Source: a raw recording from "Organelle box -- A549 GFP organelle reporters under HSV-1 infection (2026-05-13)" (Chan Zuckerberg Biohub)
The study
Live human lung adenocarcinoma cells (A549), each well carrying one GFP-tagged organelle marker, are filmed uninfected or with mCherry-tagged herpes simplex virus 1 (HSV-1) at MOI 3.

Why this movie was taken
It is one of 16 fields of infected well B2 with the GOLGA2 marker; 9 fields of uninfected well A2 are the control. The collection records organelles, cell shape and nuclei together over the course of infection. This field was not chosen for what it shows. Top left: GFP-GOLGA2 (Golgi apparatus), maximum projection that may not span the whole cell depth. Top right: label-free phase reconstructed from brightfield, one plane. Bottom left: viral mCherry, which fills infected cells, one plane. Bottom right: Hoechst (DNA), one plane. Spinning-disk confocal, 0.352 µm per pixel. Eight frames, at 0, 3, 6, 9, 12, 15, 18 and 21 h after virus was added; cells can move, divide or detach unseen between them. Fluorescence has fixed contrast and gamma 0.7; the brightest parts can saturate. Bleaching, drift and focus are uncorrected. Fields of one well may overlap and are not independent replicates.

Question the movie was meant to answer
Do the Golgi marker, cell shape, nuclei and viral mCherry signal change over 21 h after virus addition, and if so when and in which cells?

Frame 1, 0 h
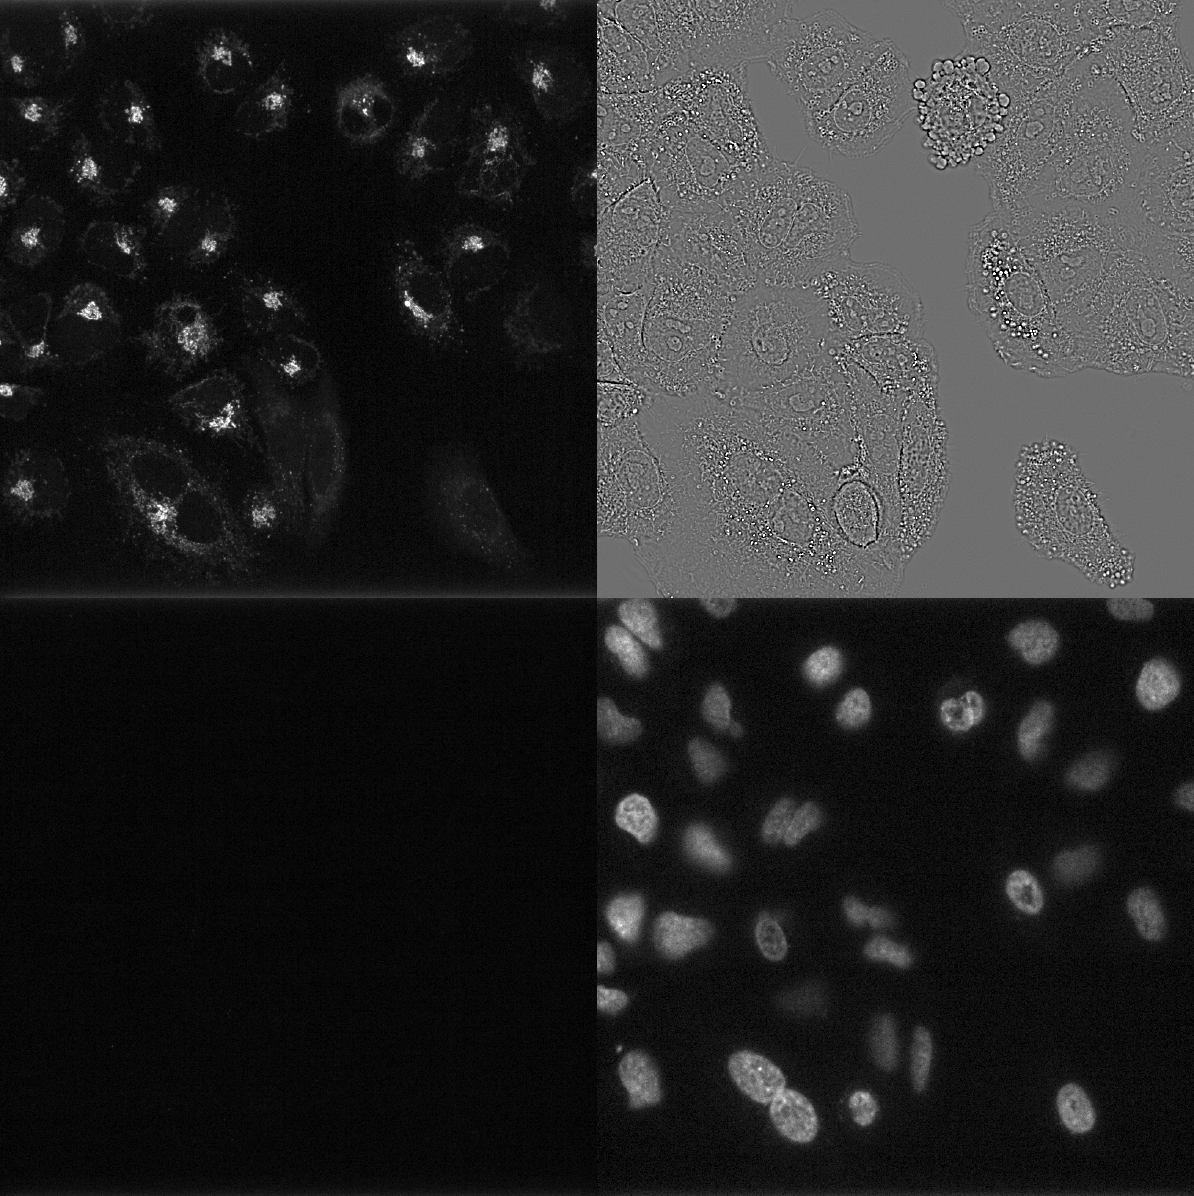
These A549 lung carcinoma cells form a loose epithelial sheet, and GFP-GOLGA2 (GM130), a cis-Golgi matrix protein, marks their Golgi. In interphase, matrix proteins and microtubules hold the stacks together as a ribbon near the centrosome, where cargo from the ER is processed and sorted. HSV-1 is known to deliver its genome to the nucleus, express genes in a cascade, replicate DNA there and use Golgi- and endosome-derived membranes for envelopment, so the experiment asks whether infection reorganises this hub, the nucleus and cell shape.

At 0 h the cells are essentially at baseline. Viral mCherry is undetectable, as expected before viral genes can be expressed, which says nothing yet about which cells have taken up virus. Most cells carry one compact GOLGA2 cluster beside the nucleus and lie flat and spread. Nuclei are mostly oval but several are already bent or notched, a shape also common in uninfected fields, so indentation alone will not report infection. The population is varied: one large cell has two nuclei, some Golgi are looser, and a few cells, including the isolated one, show only faint, diffuse marker, probably from low expression. One rounded cell is covered in blebs and has lobed, unevenly condensed DNA, while its diffuse GOLGA2 leaves two round voids, probably separate nuclear lobes. It may be stressed or leaving an abnormal division; it is too early for viral replication to be the cause.

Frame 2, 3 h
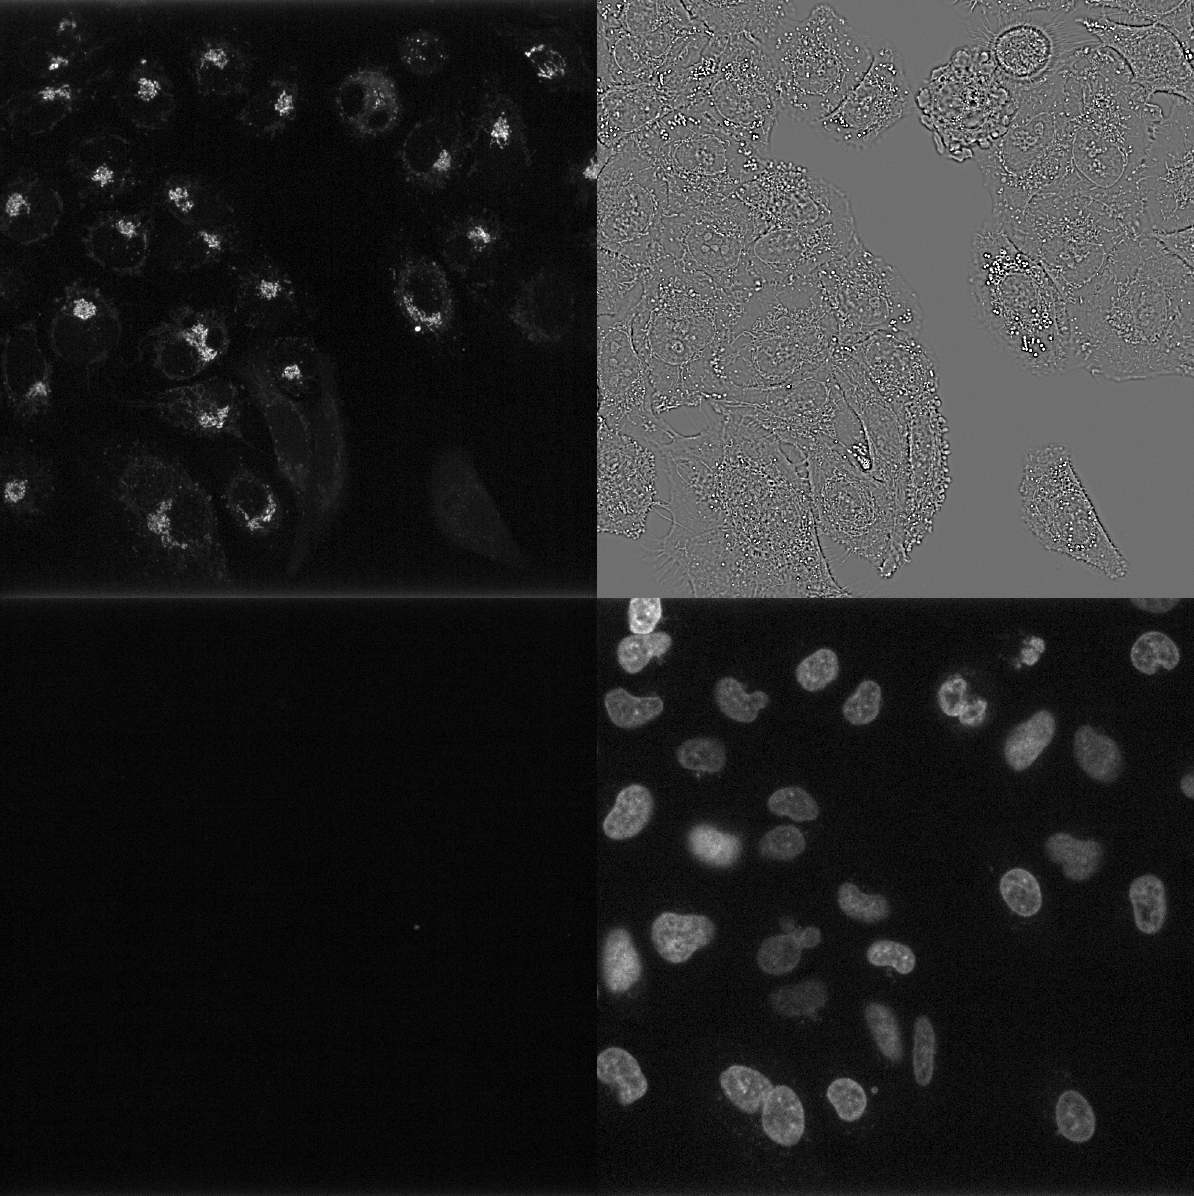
Three hours in, the sheet is still behaving like an uninfected culture. Nearly all cells keep a compact juxtanuclear GOLGA2 cluster, and no cell fills with viral mCherry. The only speck coincides with a bright GOLGA2 dot beside the granular cell, so it is probably autofluorescence or debris. Cells may already be infected but making too little reporter to detect.

The clearest Golgi change looks mitotic. Near the blebbing cell, a flat cell has rounded up on retraction fibres, its DNA has become small and clumped, and its Golgi cluster has scattered into fine puncta. This is probably prometaphase, when Cdk1 is known to phosphorylate GM130 and favour break-up of the Golgi (PMC6754406), so scattering alone cannot be read as infection.

Conversely, a small rounded cell low in the sheet has flattened, its nucleus has enlarged, and its Golgi now arcs around it. The blebbing cell has swapped round blebs for a ruffled surface, and its DNA lobes have separated. Sharper focus elsewhere shows several kidney-shaped or lobed nuclei in flat cells without mCherry, part of this line's normal range.

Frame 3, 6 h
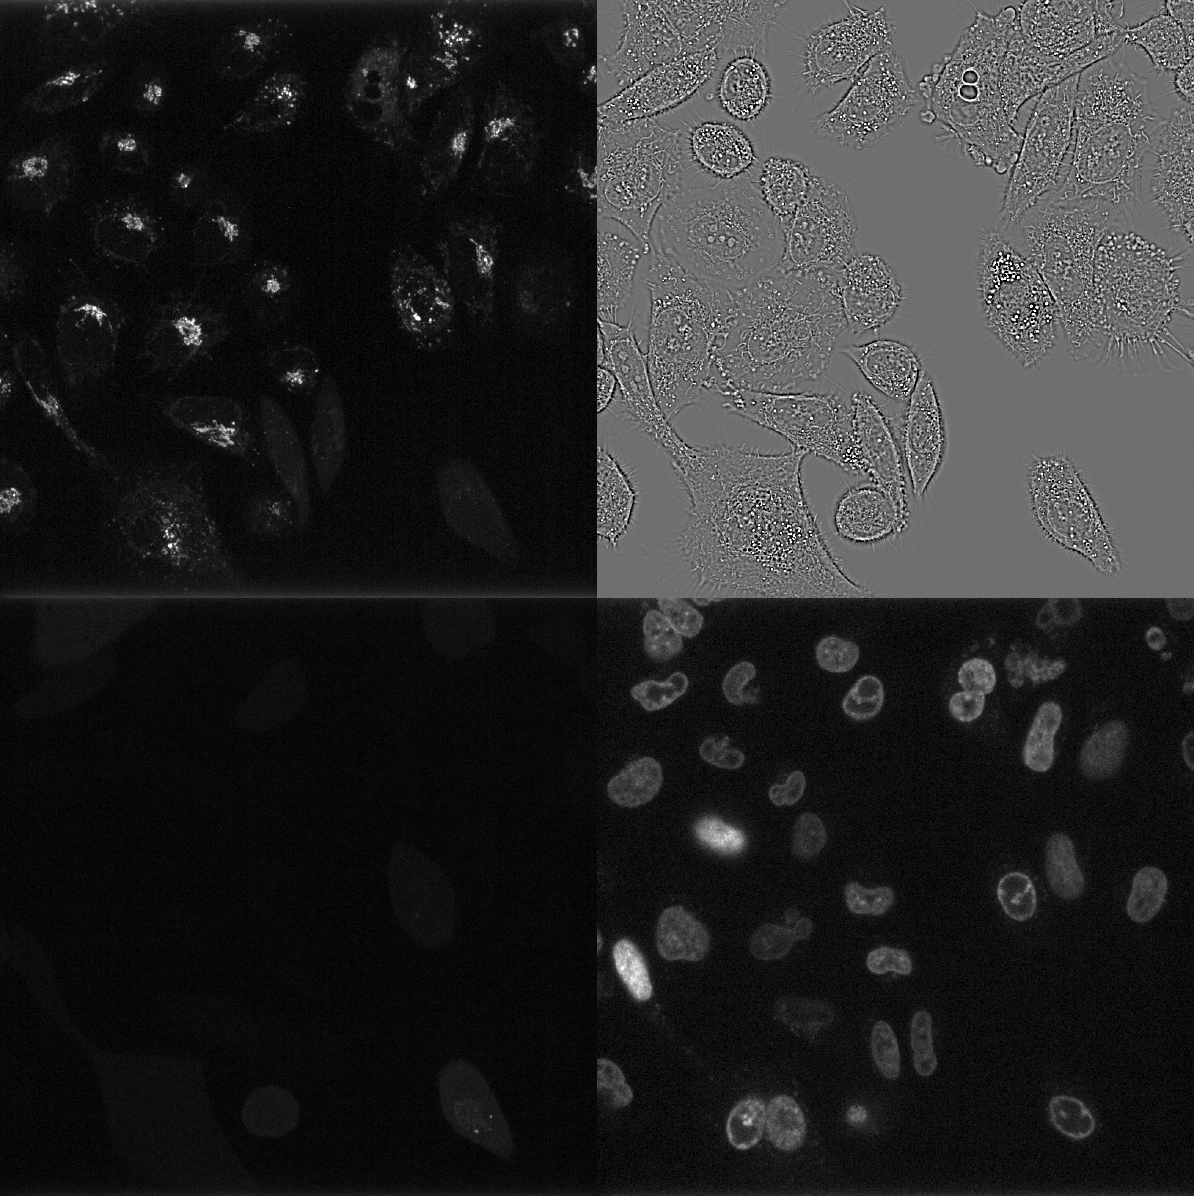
Infection becomes visible over this interval, unevenly from cell to cell. Viral mCherry now faintly fills a subset: most strongly the isolated cell, where a few bright spots already sit over the nucleus, then a cell at the sheet's upper left and a small round cell low in the sheet, and more weakly the granular and large binucleate cells. In the isolated and granular cells, and in one nucleus of the binucleate cell, Hoechst-stained DNA has moved to the nuclear rim around dark interiors. This is probably chromatin displaced by growing viral replication compartments, as described for HSV-1 (PMC5378911).

The granular cell's GOLGA2 is now widely scattered, and the binucleate cell's is looser, whereas many mCherry-negative cells keep compact Golgi. With interphase-like nuclei, mitosis is an unlikely cause; virus-driven cytoskeletal or trafficking changes are more plausible.

The sheet is also loosening as cells retract and round up. Uninfected fields stay flat and spread at 6 h, so this is probably a response to infection even in rounded cells without detectable mCherry. Such cells still have compact Golgi.

Division seems to be failing nearby. Where the cell rounded at 3 h, DNA now forms a cluster of small lobes rather than two daughter nuclei, and the blebbing cell appears to have respread with two round nuclei and large vacuoles.

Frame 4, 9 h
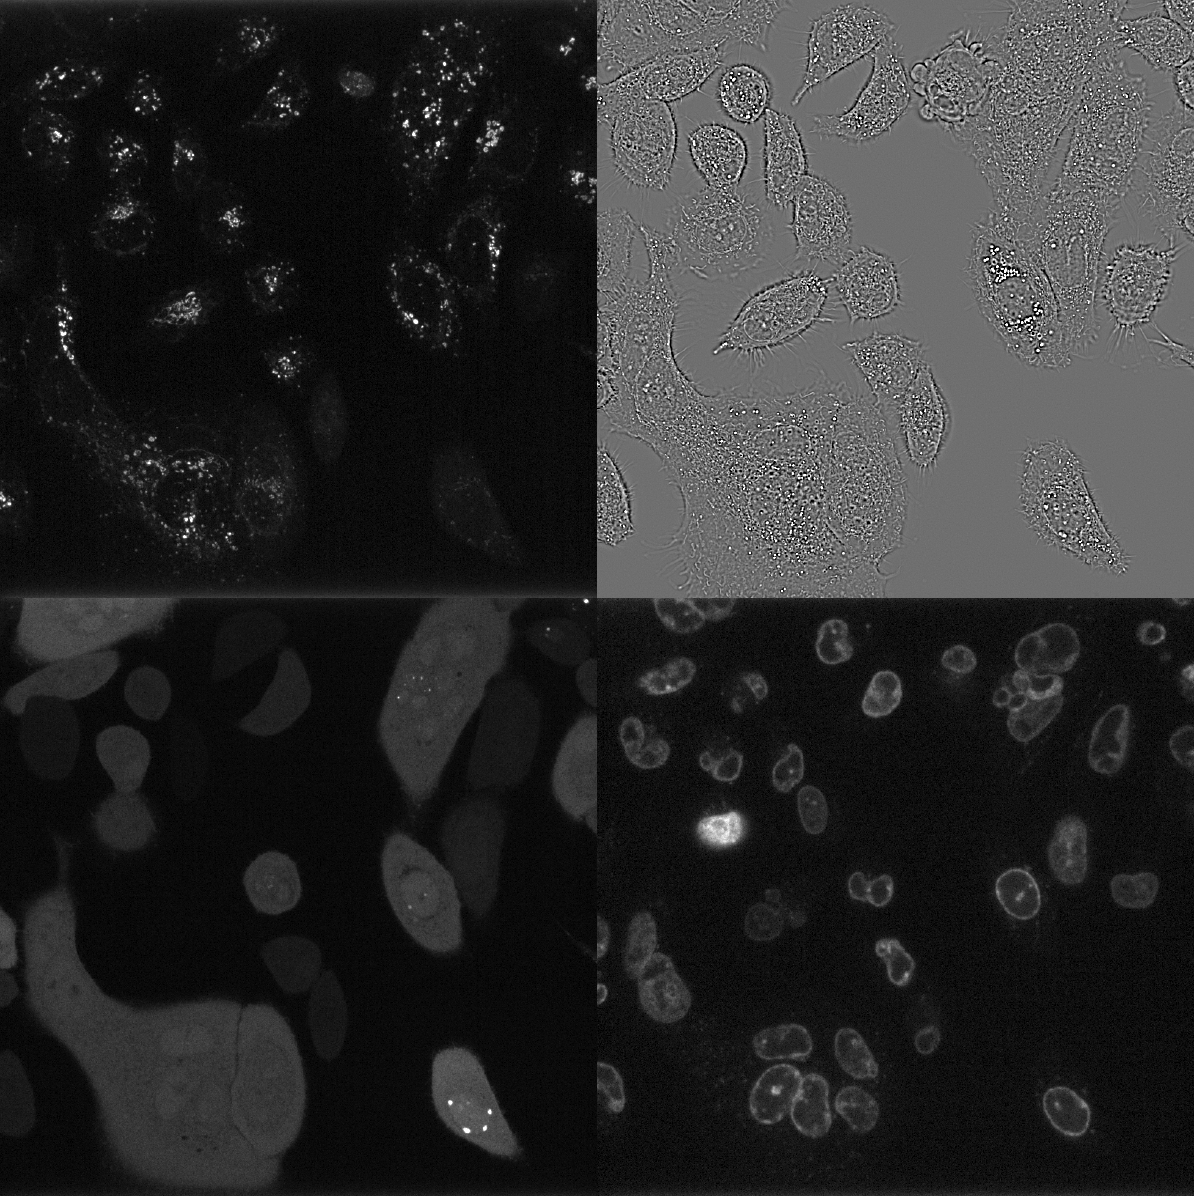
Viral gene expression is now widespread but still staggered. mCherry fills most cells, ranging from barely detectable to bright in the isolated cell, which keeps intense spots in or over its nucleus. Different viral doses or host-cell states could explain the spread; in Vero cells at MOI 5, onset differed by more than 3 h between cells (PMC5671993).

Neighbours appear to be fusing. The large binucleate cell is now part of a continuous mCherry-filled body with five nuclei, so it has probably taken in the elongated cell and at least one more neighbour. A thin gap separates this body from a two-nucleus neighbour, itself probably new: it stands where a round mCherry-positive cell met a spindle-shaped one with diffuse GOLGA2, and it combines that diffuse marker with fine puncta. On the left, a rounded cell and the flat cell below it, both mCherry-negative at 6 h, are joined by a neck and filled about equally. Another multinucleate body includes small DNA lobes like those left by the failed division. Viral glycoproteins on the cell surface can mediate such fusion (PMC8472851), though unseen movement or overlap is not excluded.

GOLGA2 has broken into dispersed puncta in the five-nucleus and upper bodies, and clusters are loosening even in weakly mCherry-positive cells. Hoechst-stained rims now mark most nuclei, consistent with expanding replication compartments.

Some mCherry-negative cells remain retracted. A blebbing one now sits where the vacuolated cell was, so its respreading may not have meant recovery.

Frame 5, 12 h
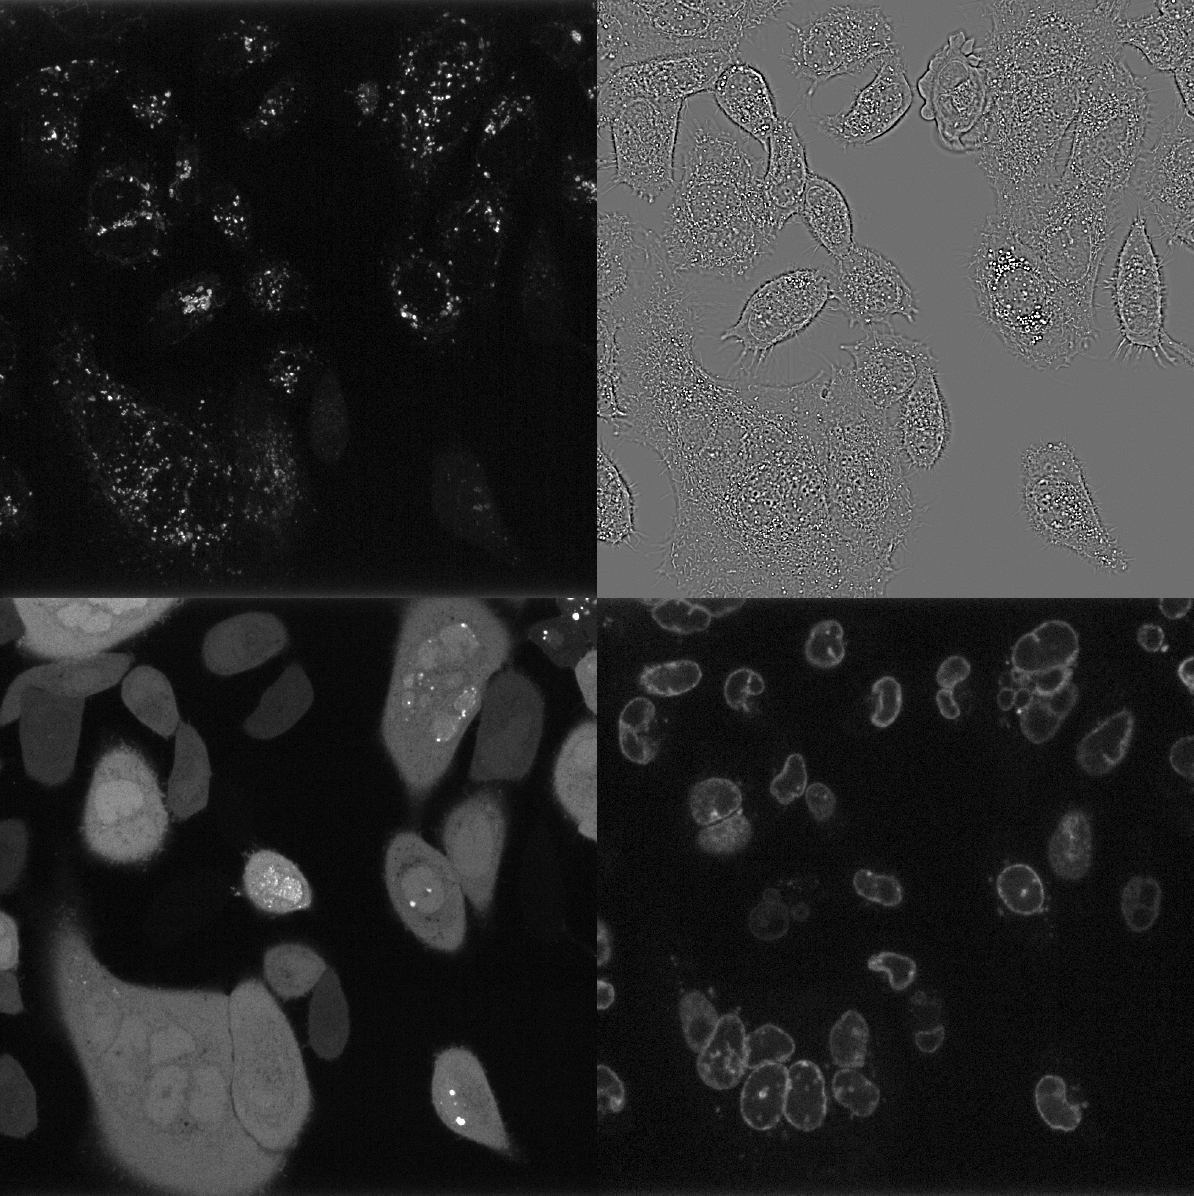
Infection is now advancing mainly through stronger viral expression and cell fusion. mCherry rises in most positive cells, roughly four- to fivefold in the small central cell, which gains dense spots in and around its nucleus, and at least as steeply in the body forming on the left.

There, the rounded cell and the flat cell below it have gone from two bodies joined by a neck to one spread, bright body with two abutting nuclei, and their separate GOLGA2 clusters have become scattered pieces around and between them. The flat cell's exceptionally bright Hoechst signal has fallen close to its partner's, fitting shared contents, although chromatin change could also lower it. In the large five-nucleus body, the elongated part's two nuclei have moved in beside the others and GOLGA2 puncta are more evenly dispersed, supporting a shared cytoplasm. Its neighbour remains separated by a thin gap.

mCherry spots now line nuclei in the upper syncytium. In the isolated cell fewer spots remain and the nucleus is indented. They may be viral assembly sites or protein aggregates.

Among nearly mCherry-negative cells, one keeps a compact Golgi but another, above the central cell, has already split its cluster into separate puncta. Dispersal therefore follows infection broadly but can begin before the reporter is clear. Several rounded cells have re-elongated or spread, so earlier retraction was partly reversible.

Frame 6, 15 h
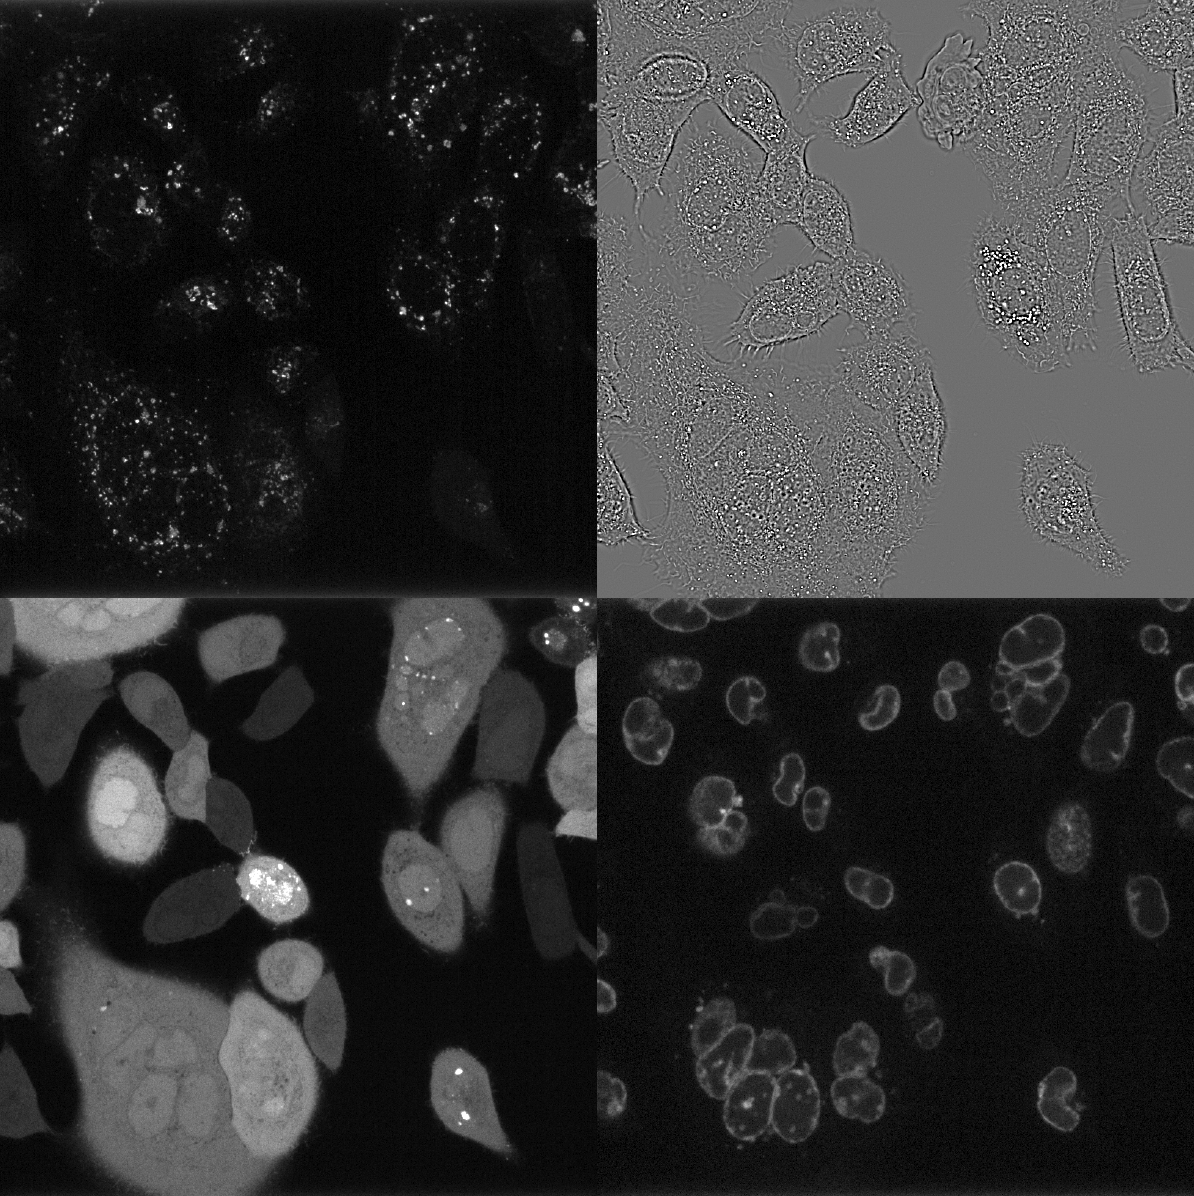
Infection is now reaching the holdouts. Three cells with little or no mCherry at 12 h now fill faintly: two touching the bright central cell, and the elongated cell at the sheet's right side. mCherry specks dot the contacts with the central cell, so local spread is possible, but late expression from the original inoculum would look the same. The holdout with the compact Golgi is one of these; its GOLGA2 cluster has loosened into several clumps as mCherry appeared, strengthening the link between infection and Golgi dispersal.

In established infections, viral product keeps accumulating. The central cell's spots have enlarged into dense clumps, and the two-nucleus fusion body has brightened, especially over one nucleus, while its lower nucleus has become smaller and lobed.

The large syncytium has changed little, but its two-nucleus neighbour is now clearly brighter across a sharp boundary. Freely shared cytoplasm should even out that difference, so these two probably remain unfused.

